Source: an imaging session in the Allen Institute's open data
# The favourite picture of many visual cortex interneurons is the one most like no picture

A mouse watched eight photographs flash on a screen for an hour. Of 412 inhibitory neurons in her primary visual cortex, 180 were most active during the same photograph. That looks like a strong shared response, but the end of the session suggests the opposite. When the pictures stopped, those cells became far more active still. The likeliest reading is that the stream of pictures had been holding them down all along, and that their favourite was the picture that held them down least.

The mouse had a bias of her own. She had not mastered her task, and she reacted to a change of picture mainly when it went in one direction along a ranking of the eight. Her interneurons signalled the changes she ignored as strongly as those she acted on.

## The circuit and the experiment

Cortical inhibition comes from several families of cells. Parvalbumin cells inhibit the bodies of excitatory neurons, and somatostatin cells inhibit their dendrites. VIP cells, which are concentrated in the upper layers, mainly inhibit other interneurons, especially somatostatin cells, and are inhibited by them in return. Lamp5 cells and the rarer Sncg cells are concentrated in and just below layer 1. Because these cells inhibit each other, a stimulus can raise one kind of inhibition while lowering another.

In this four-month-old female, all of these families were targeted with the calcium indicator jGCaMP8s, so no cell's family is known. Eight planes under one patch of cortex, 400 µm wide, were imaged about 11 times a second. They ran from layer 1 to roughly the top of layer 4. Below, "upper" means the 208 cells at 42–167 µm, and "deeper" the 204 cells at 205–327 µm. Activity is given in standard deviations (SD) of each cell's own signal during the task. "Inferred firing" is an uncalibrated estimate of spiking with the slow decay of calcium removed.

The session belongs to the training stage in which natural pictures replace gratings. A picture appeared for 0.25 s, followed by 0.5 s of grey, and repeated until another took its place. Licking 0.15–0.75 s after a change earned water. There were 4,796 flashes and 303 changes, 21 of which came with free water. The head-fixed mouse ran on a wheel 83% of the time, and her median speed was 29 cm/s. Activity began to rise within about 50 ms of each flash at every depth. Pictures are named here by their catalogue numbers; their content was not available.

## One picture partly mimics the absence of pictures

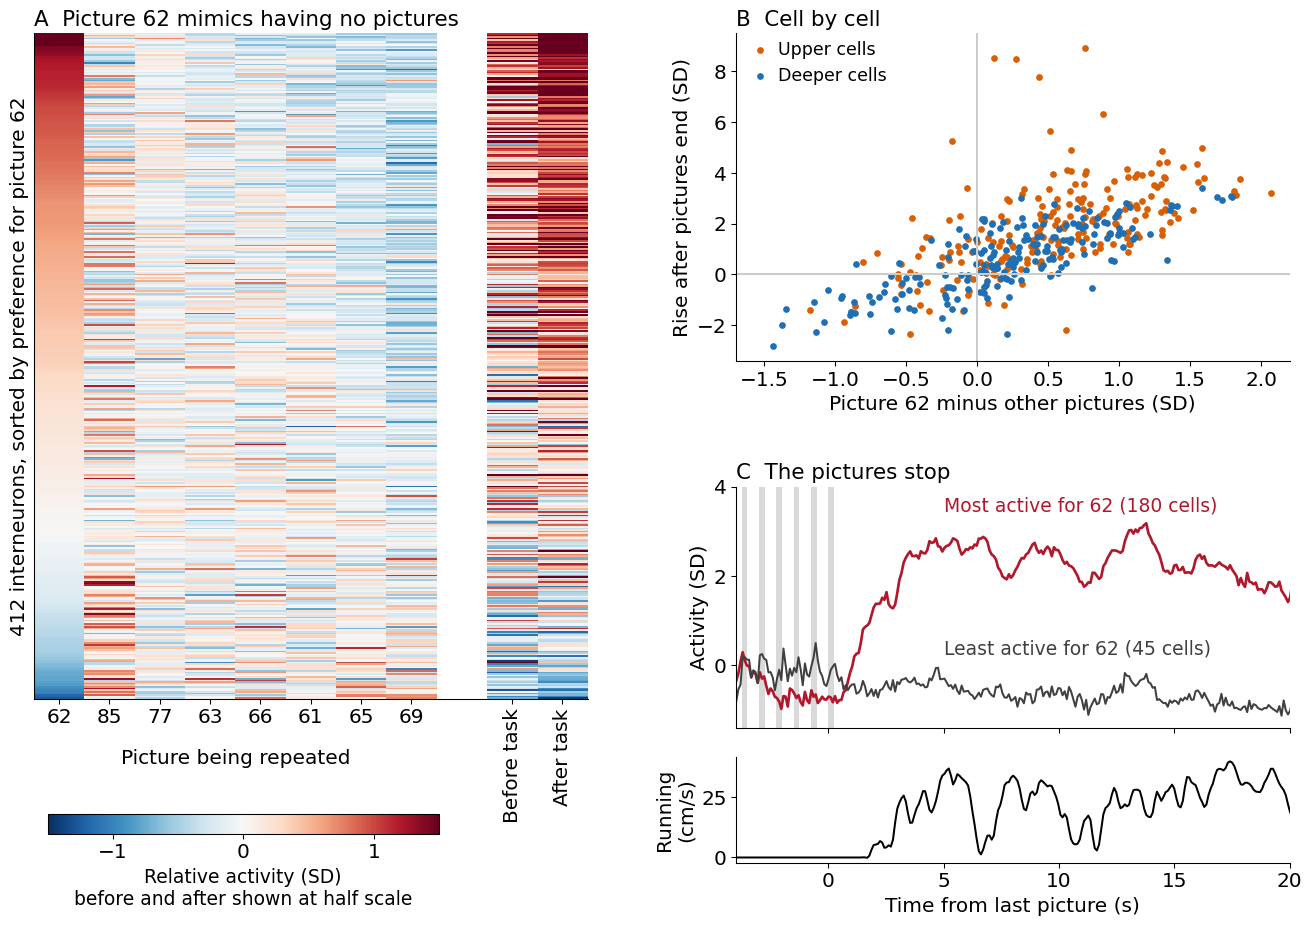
Nearly every interneuron, 98%, held a different level of activity depending on which picture was being repeated. The preferences were lopsided. Picture 62 was best for 44% of cells and picture 85 for 20%, while each of the other six was best for only 4–8%. Picture 69 was the worst for 34%. Cells that favoured 62 in half of the picture runs were a median 0.74 SD more active for it in the other half, and their inferred firing was almost doubled.

Differences in speed do not account for this. The mouse averaged 29 cm/s during picture 62 and 22–35 cm/s during the others, and 166 cells still preferred it once speed was allowed for. Running did seem to amplify the preference, which shrank to about a third on the few flashes when she stood still. It was present in both halves of the hour. It was also present without any correction for light from the neuropil, the mesh of axons and dendrites around each cell.

After the last flash the screen presumably stayed grey, though this was not logged, and the population became more active than in any equally long stretch of the task. Over the final 18 s, 55% of cells stood more than 1 SD above their level in the task's last three minutes, and 8% stood that far below it. The more a cell favoured picture 62, the more it rose (rank correlation 0.73; panel B). The 180 cells that preferred 62 rose by a median 2.0 SD. The 45 cells for which 62 was the worst picture fell by 0.9 SD. No other picture matched the picture-free state in this way. Much the same cells also waxed and waned together while a picture stayed unchanged, and allowing for such shared swings lowered the correlation to 0.40.

The ending happened only once, and it roused the mouse from a 14 s rest, so arousal is a serious rival. Three observations weigh against it being the whole story. The cells started climbing about when the next flash was due, and had gained 1.4 SD before the wheel moved (panel C), against about 0.3 SD before an ordinary start. They then stood 1.8 SD above their level during similar running late in the task. And the same pattern appeared an hour earlier, in the seconds before the first picture (correlation 0.52).

Other work offers a mechanism. VIP cells respond to low-contrast gratings and are suppressed by high contrast, while somatostatin cells do the reverse (Millman and colleagues, eLife, 2020). In this same task, familiar pictures suppress VIP cells, which ramp up when a flash is omitted, whereas novel pictures excite them (Garrett and colleagues, eLife, 2020). How well this mouse knew her pictures is unknown. Sncg cells are almost always suppressed by gratings (Bugeon and colleagues, Nature, 2022). My guess is that picture 62 offers little contrast to the part of the visual field that this patch serves. It would then recruit little inhibition onto those families and leave them partly released.

A single scale of picture strength cannot explain everything, however. Picture 62 did evoke a small rise with each flash, averaging 0.16 SD against up to 0.30 for the others. But picture 69 was just as weak, at 0.17 SD, and produced the lowest sustained level of all. Picture 85 was weaker still, at 0.10 SD, yet its pattern bore no overall resemblance to the picture-free state. Particular features of the pictures must matter too.

## Upper cells hold a level and deeper cells follow the flashes

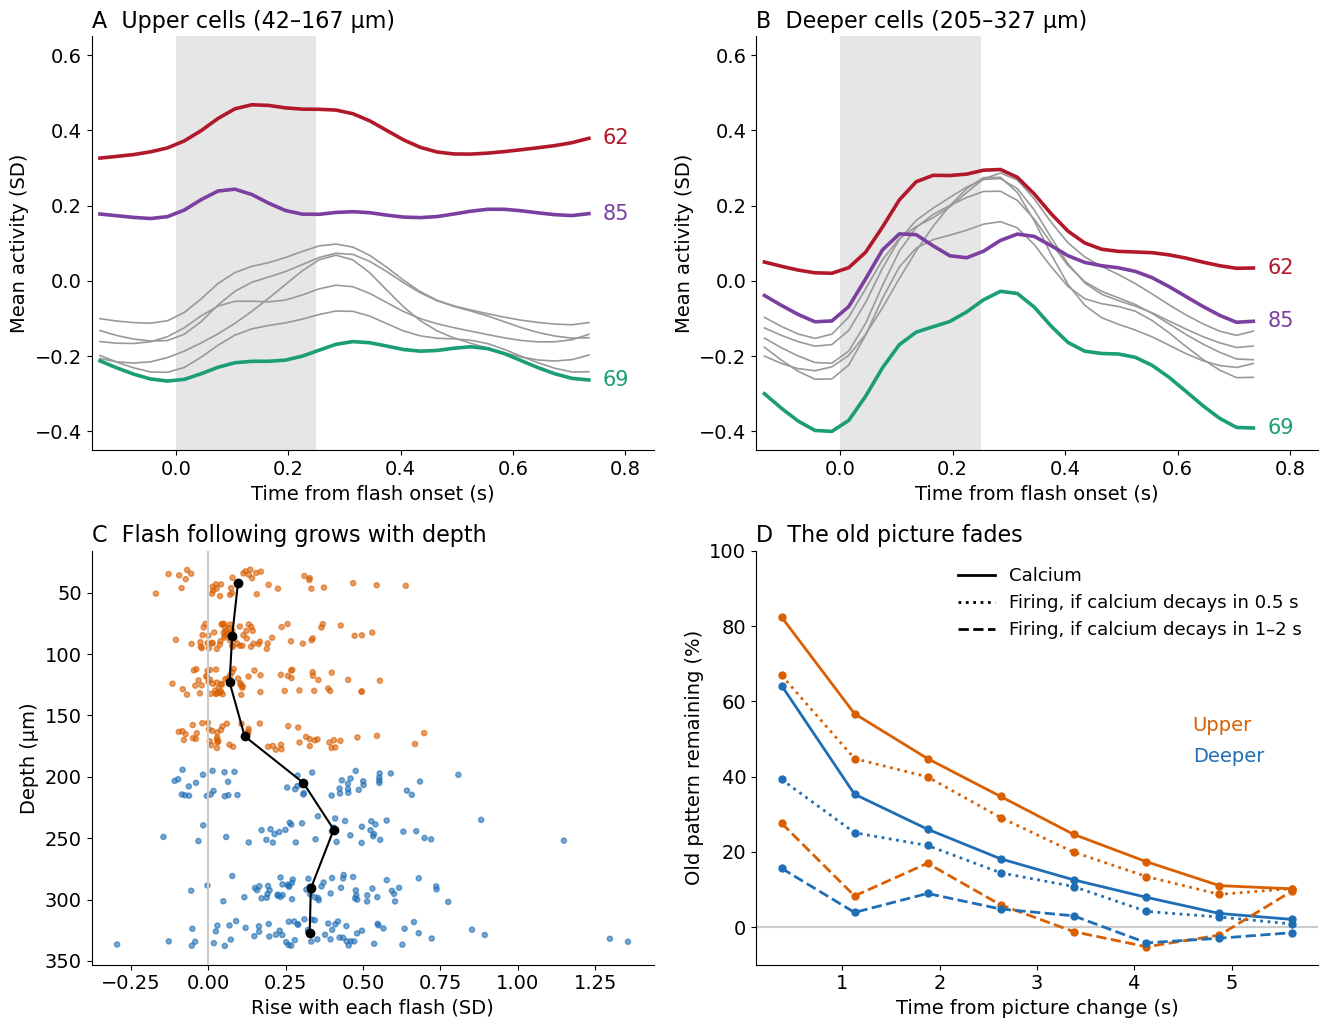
The typical upper cell barely marked the individual flash. Its signal rose by 0.08 SD, about 2% in fluorescence, on top of a level set by the picture (panel A). The typical deeper cell rose by 0.31 SD, about 7%, and fell back during the grey (panel B). Slow calcium alone is unlikely to explain the flatness above. The median upper cell's inferred firing was the same during flash and grey, whereas the median deeper cell's was 2.1 times higher during the flash.

The shift came at around 200 µm and was a change in the mixture of cells (panel C). Clear flash followers, which rose by more than 0.25 SD, made up 25% of upper cells and 58% of deeper ones. Release after the last picture ran the other way, exceeding 1 SD in 68% of upper cells and 41% of deeper ones. The two properties were opposed in single cells as well. Cells that preferred picture 62 rose by a median of only 0.07 SD per flash, while those least active for it rose by 0.42 SD.

Upper cell bodies were also smaller, about 12 µm across against 15 µm. Size and depth fit the known anatomy, with small VIP and related cells above giving way to larger parvalbumin and somatostatin cells that are driven by visual input. That assignment is an inference. The neuropil also flashed more strongly at depth. A stronger correction for it roughly halved both rises but preserved the difference. The two sets of planes were imaged by different beams, so the exact position of the step deserves caution.

## The old picture lingers in calcium for seconds

At the very end of each grey interval, the pattern across cells identified the repeating picture on 99.5% of held-out flashes, where chance is 12.5%. It is tempting to call this the memory that the task requires, since the mouse must compare pictures across the gap.

Much of it may be slow calcium (panel D above). During the second flash cycle after a change, about a second in, the upper cells' calcium still held 57% of the old picture's pattern and the deeper cells' held 35%. Their inferred firing held only 8% and 4%, which would mean that firing switches largely with the first new flash. But that estimate attributes a decay of 1–2 s to calcium. If calcium decays in half a second, firing still held 45% and 25%.

Inferred firing late in the grey still identified the picture about 60% of the time. Some picture-specific firing may thus bridge the half-second gap, though imperfect removal of the calcium tail could give the same result. Only electrical recordings could settle how long the firing itself lasts.

## The mouse reacts to changes mostly in one direction

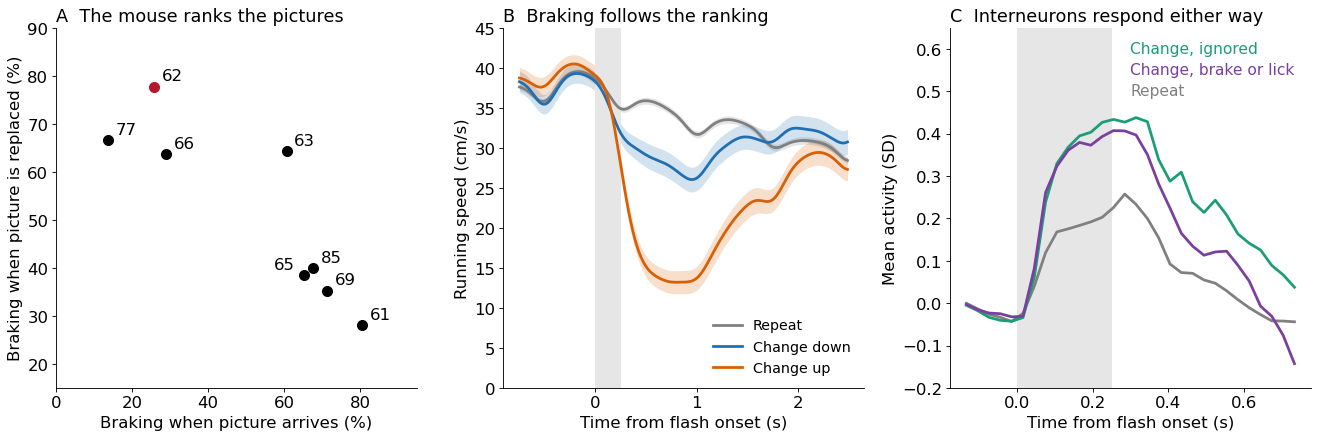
By the task's own score, the mouse was near chance. She earned water on 34 of 282 changes (12%) and licked on 4 of 41 sham changes (10%). But the score hides what she noticed. She licked within 1.5 s of 34% of changes, against 9% of comparable repeats. Her median delay was 0.80 s, just past the deadline, so 63 of those 97 responses earned nothing. Her licking also waned, from 50% of changes in the first half hour to 20% in the second.

Her legs were quicker than her tongue. When she was running, she braked to less than half her speed after 51% of changes and 15% of repeats, and the slowing began within about 0.2 s.

Braking depended on both the new picture and the old one. She braked on 81% of arrivals of picture 61, but only 28% of the times it was replaced. Picture 62 was the reverse: 26% when it arrived and 78% when it was replaced. Across the eight pictures, the two rates were strongly opposed (correlation −0.87; panel A). One ranking captures this, with 61 at the top and 62 and 77 at the bottom. On trials not used to build the ranking, she braked for 73% of 116 upward changes and 30% of 119 downward ones (panel B). She licked for 51% and 18%.

A plausible guess is that at this stage she responds to a rise in some simple quantity, such as overall contrast, and has yet to learn that any difference counts. Although picture 62 sits near the bottom, resemblance to the picture-free state did not reliably predict her ranking across all eight (p = 0.25). This patch sees only a small part of the screen, and she may be using other parts.

## Interneurons signal the changes she ignores

A new picture nearly doubled the population's flash response, from 0.17 to 0.32 SD. With the picture itself held equal, 58% of cells responded more to a change than to a repeat, and 1% responded less. The difference appeared in the first tenth of a second, before she slowed. The pattern across cells 0.1–0.2 s after onset ranked a change above a repeat in 90% of held-out comparisons.

This signal hardly depended on what she did next (panel C above). It measured 0.32 SD on 144 changes followed by a brake or lick, and 0.34 SD on 108 changes that she ran through without either. The ignored changes were just as distinguishable from repeats, at 92%. For a given picture, the strength of the change pattern predicted her reaction only weakly, at 55–57% where chance is 50%. Changes up and down her ranking evoked responses of similar size.

The probable source is adaptation: inputs that carry the repeated picture weaken, and a new picture arrives through fresh ones. Whatever its source, evidence of a change was present in this cortex on the trials she let pass. Her failures more likely lie in her motivation, or in how the rest of the brain uses that evidence.

## Stopping to drink quiets most interneurons

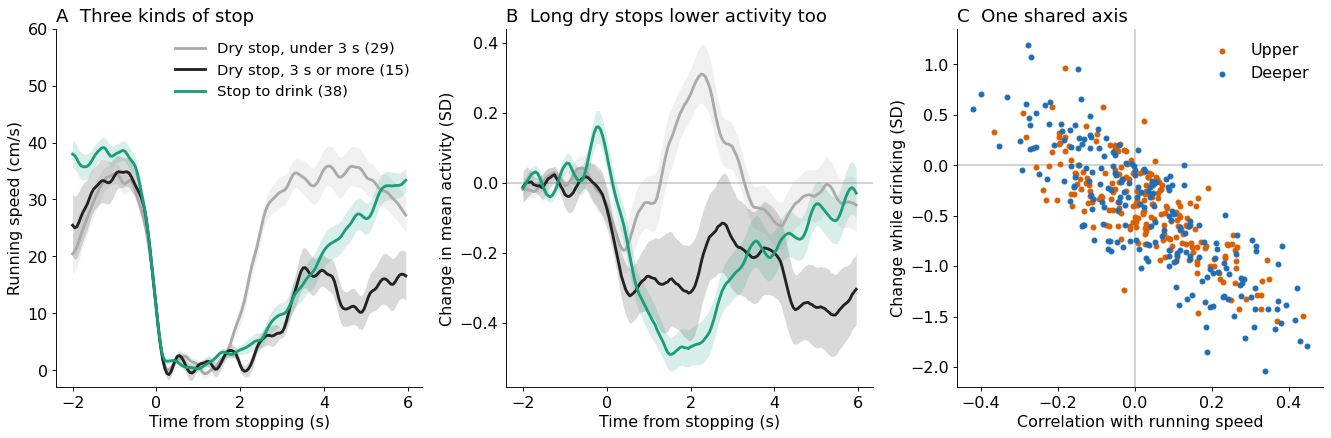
In the 1.5–3 s after a rewarded change, 64% of interneurons fell significantly and 8% rose. Earned and free water had the same effect. The mouse stopped in order to drink, and a long stop may explain much of the fall. One to two seconds into 38 stops for water, the population was down by 0.46 SD. In 29 shorter stops without water, it had already recovered by then, ahead of her return to running. But in 15 dry stops lasting at least 3 s, nearly as long as a drink, it was down by 0.29 SD (panels A and B). These were too few to establish the remaining gap (p = 0.2).

Drinking moved the cells along the same axis as locomotion. Over the session, 46% of cells were more active at higher speeds and 24% were less active. The more a cell followed running away from rewards, the more it fell during drinking (correlation −0.80; panel C), and dry stops sorted the cells in the same way. Once running and licking were taken into account, reward itself added almost nothing to the prediction of activity.

Elsewhere, reward activates most VIP cells across the cortex early in learning an auditory task (Szadai and colleagues, eLife, 2022). Here, 78% of the cells preferring picture 62, the best candidates for that family, fell during drinking. An activation could have been hidden by the response to the change or by the stop.

I suspect that a long stop takes this restless mouse out of her active state, lowering the neuromodulatory drive that accompanies locomotion, and drinking may deepen that. Pupil size was not available to test this, and small vertical movements of the brain may contribute in individual cells. Even so, the pictures mattered more than movement. They uniquely explained 14% of the median cell's variance, against 3% for running.

## Upper cells share a taste, and a few cells mark the extremes

Neighbours had no special taste in common. Cells in different planes less than 50 µm apart sideways had picture preferences no more alike than cells over 300 µm apart (correlations of 0.14 and 0.15). Depth mattered mainly because upper cells agreed. Their preferences correlated at 0.22, whereas deeper cells were no more like each other (0.07) than like upper cells (0.10). Fluctuations unexplained by pictures or behaviour were also shared most among upper cells, and overall their correlation fell only from 0.18 to 0.15 sideways. This would fit a common influence on the upper families and more varied visual input below.

Four cells near the surface, three at 42 µm and one at 85 µm, were the extreme case of release. They spent most of the hour near baseline, with occasional bursts that they tended to share (correlations of 0.4–0.6). When the pictures ended, their fluorescence rose to three or four times baseline, or by 8–9 SD. They were also highly active before the task. Three of them preferred picture 85, so that picture may release some of these cells as well. Their depth and their suppression would suit Sncg or other layer 1 cells, but that is a guess.

Two cells at 327 µm were their mirror image, and the strongest flash followers in the sample. They brightened by 35–73% with each flash of seven of the pictures, but by only 11% and 17% for picture 62. They dimmed when the pictures ended. Cells like these, driven by almost any picture, are natural candidates for supplying the inhibition that holds the others down, although nothing here shows a connection.

Indifferent cells were rare. Only nine did not distinguish the pictures, and most of those had signals barely above the noise. Just one, at 123 µm, neither distinguished the pictures nor followed the flashes. It was quiet all hour apart from one large episode lasting about 18 s, whose cause is unknown. Silent cells are harder to find in such images, so their true share may be higher.

## What this session suggests

In this one mouse, visual input appears to shift activity between two overlapping sets of interneurons. One set, commoner at depth, is driven by each flash. The other, commoner near the surface, was most active in two brief spells without pictures, and may report each picture by how far it is held below that level. For such a cell, a "preferred" stimulus may simply be the least suppressive one, which becomes apparent only when the stimuli stop. Identifying the cells' families, and showing picture 62 at several contrasts among long grey intervals, would test this reading directly.

